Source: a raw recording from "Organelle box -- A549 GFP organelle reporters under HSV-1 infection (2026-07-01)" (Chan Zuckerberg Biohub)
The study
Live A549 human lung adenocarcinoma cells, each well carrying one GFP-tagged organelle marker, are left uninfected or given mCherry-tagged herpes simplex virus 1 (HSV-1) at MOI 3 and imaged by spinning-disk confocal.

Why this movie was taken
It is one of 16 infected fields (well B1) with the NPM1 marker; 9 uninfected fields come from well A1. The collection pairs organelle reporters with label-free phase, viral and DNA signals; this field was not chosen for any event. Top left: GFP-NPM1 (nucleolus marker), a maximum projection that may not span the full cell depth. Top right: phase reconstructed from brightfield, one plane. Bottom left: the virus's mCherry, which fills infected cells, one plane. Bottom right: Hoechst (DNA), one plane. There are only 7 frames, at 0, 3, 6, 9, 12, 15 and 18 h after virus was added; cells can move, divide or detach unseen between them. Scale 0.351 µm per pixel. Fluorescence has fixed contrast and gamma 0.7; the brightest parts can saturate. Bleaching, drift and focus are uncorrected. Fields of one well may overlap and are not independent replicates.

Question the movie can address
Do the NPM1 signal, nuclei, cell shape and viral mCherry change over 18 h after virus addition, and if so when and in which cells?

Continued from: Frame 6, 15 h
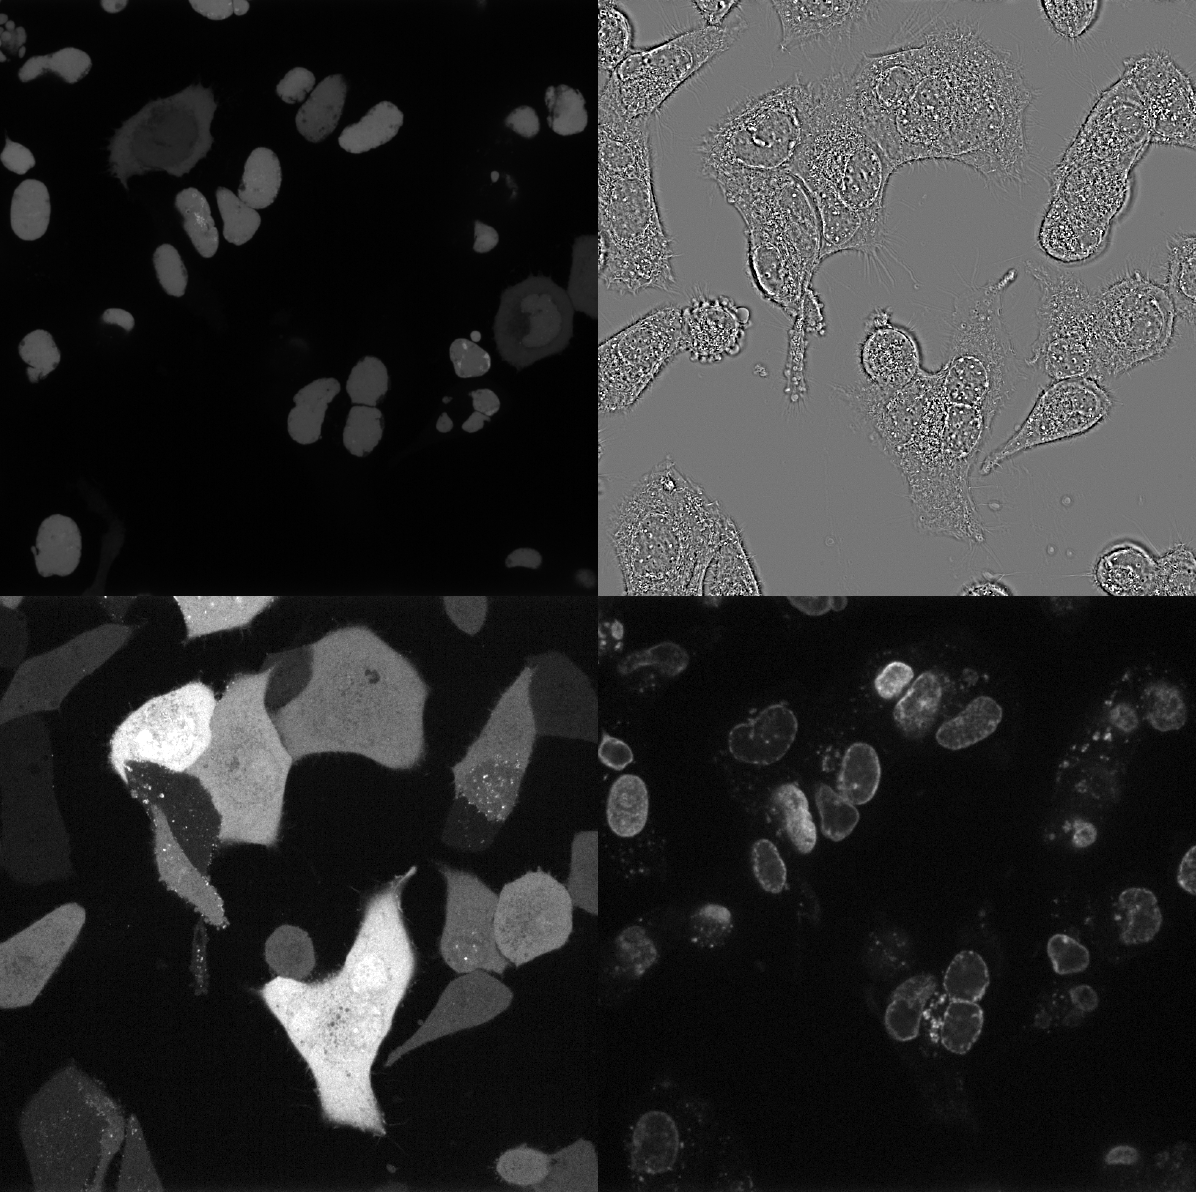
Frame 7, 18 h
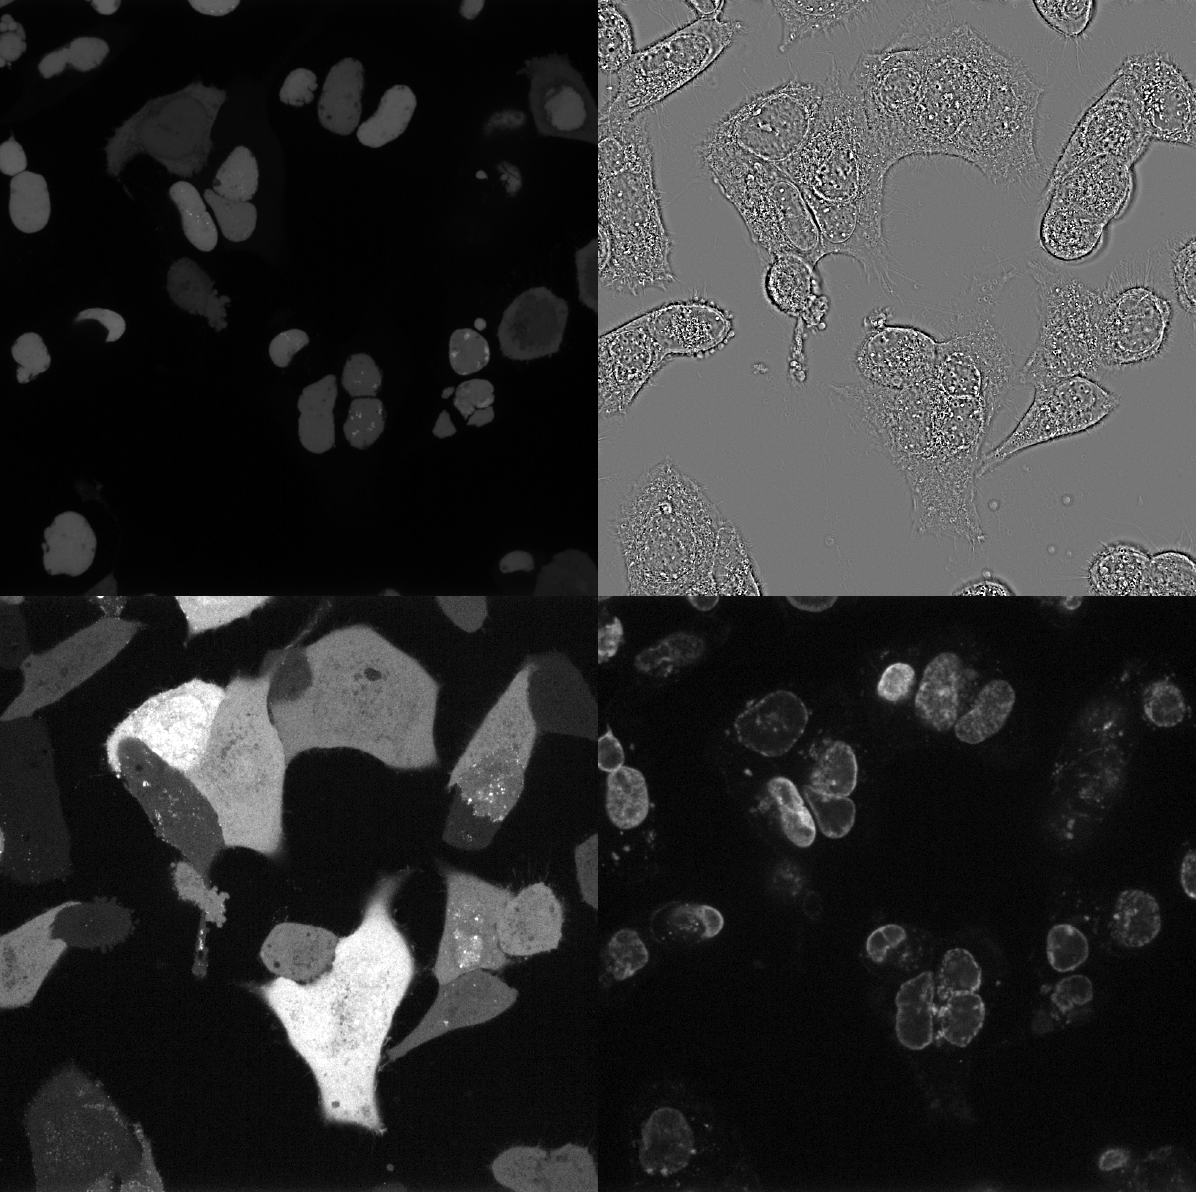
Loss of NPM1 containment is spreading, and it still doesn't follow reporter level. The slender cell below the wedged cell has contracted into a blebbing remnant, and GFP-NPM1 now fills it where an intact nucleus stood at 15 h. Its Hoechst is faint, so this is probably cell collapse, although it retains mCherry. At the upper right, a still-spread cell with faint mCherry now has cytoplasmic NPM1 around a brighter nucleus, and a cell at the field's lower edge has cytoplasmic NPM1 too. The earlier rounded leaker's nucleus is now darker than its cytoplasm, as in the first positive cell. The triangular cell still holds NPM1 in its nuclei, and small bright NPM1 foci have reappeared in the two abutting ones; these may be regrouped nucleolar remnants.

The blebbing cell called probably apoptotic at 15 h has elongated again and is now weakly mCherry-positive, so late infection with reversible blebbing fits better, despite its persistent NPM1 crescent. The round cell beside the triangular one has flattened, brightened and acquired vacuoles; its lobed nucleus probably came into the imaged depth.

The wedged cell's NPM1 is nearly uniform as its infection proceeds. Most infected cells remain attached, so 18 h shows advanced nuclear disruption without widespread lysis.

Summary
HSV-1 replicates in the nucleus, so its gene expression should disturb nucleoli and chromatin as the viral reporter rises. At 0 h most A549 nuclei held compact NPM1 nucleoli. By 3–6 h many nucleoli had loosened into granules, largely before detectable mCherry, and by 6 h cells were retracting from one another. One cell became clearly positive at 6 h and a few others faintly so. By 9 h the first was bright, with Hoechst confined to a nuclear rim and an internal strand, probably because replication compartments displaced chromatin. Expression then spread unevenly to most remaining cells by 15–18 h, through staggered primary infection, spread between cells, or both. From 9 h several positive outlines held two or three nuclei, suggesting some fusion. NPM1 became nearly uniform in most nuclei. At 15 h it filled the cytoplasm of at least three infected cells, including the first, and by 18 h that of at least three more, suggesting a damaged nuclear envelope or altered transport. Cell shape did not follow one path: some infected cells rounded or collapsed, while others stayed spread or flattened again.

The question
Yes for timing; only partly for cause. All four features change. NPM1 loosening appears at 3–6 h, mCherry from 6 h with a steep rise by 9 h, and rim-weighted Hoechst faintly at 6 h in the triangular cell and clearly from 9 h. Cytoplasmic NPM1 appears at 15–18 h. Retraction is clear at 6–9 h, but later shape changes vary between cells. The first positive cell and the triangular cell show the nuclear changes best.

Three uninfected fields, imaged the same way, keep compact nucleoli for 18 h: nearly uniform nuclei stay at or below about 12%, against about 40% here at 9 h and 80–90% at 15–18 h. They also divide and close their gaps, while cells here occupy less of the field, from about 75% to 60–63%, with no clear mitosis. Light, dye, bleaching and focus alone therefore do not explain the changes. The controls come from another well, not described as mock-inoculated, so inoculum or well effects remain possible for the early loosening. Three-hour gaps also leave some identities and the order of events uncertain.

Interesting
1. NPM1 leaks without following reporter level. A faintly positive cell leaks by 18 h, while the bright triangular cell keeps NPM1 nuclear. Uninfected cells show cytoplasmic NPM1 around division, but the clearest infected leakers keep the same interphase nucleus. Infection stage or lamina damage may matter more than expression level. The leakage is clear, its cause uncertain. Test with frequent imaging of lamin and a nuclear-import reporter, with and without an inhibitor of viral DNA replication.

2. The triangular cell had two abutting nuclei early and three within one mCherry outline from 9 h to 18 h; two other outlines each took in two nuclei from apparently separate cells. Uniform reporter inside them, with sharp steps at other contacts, favours virus-induced fusion; moderate confidence. Against it, two nuclei in one outline keep different NPM1 levels for 9 h, and clinical HSV-1 isolates rarely form syncytia although mutants that do are easily isolated (PMC13556964). Test with membrane-labelled z-stacks and mixing of two differently labelled cell populations.

3. One probably continuous cell blebbed, re-spread, blebbed again, then elongated with a crescent of NPM1 and weak mCherry at 18 h. Blebbing may therefore be reversible and the crescent a nuclear rearrangement rather than apoptosis. Confidence is low because tracking is sparse. Test with five-minute imaging, a caspase reporter and matched uninfected cells.

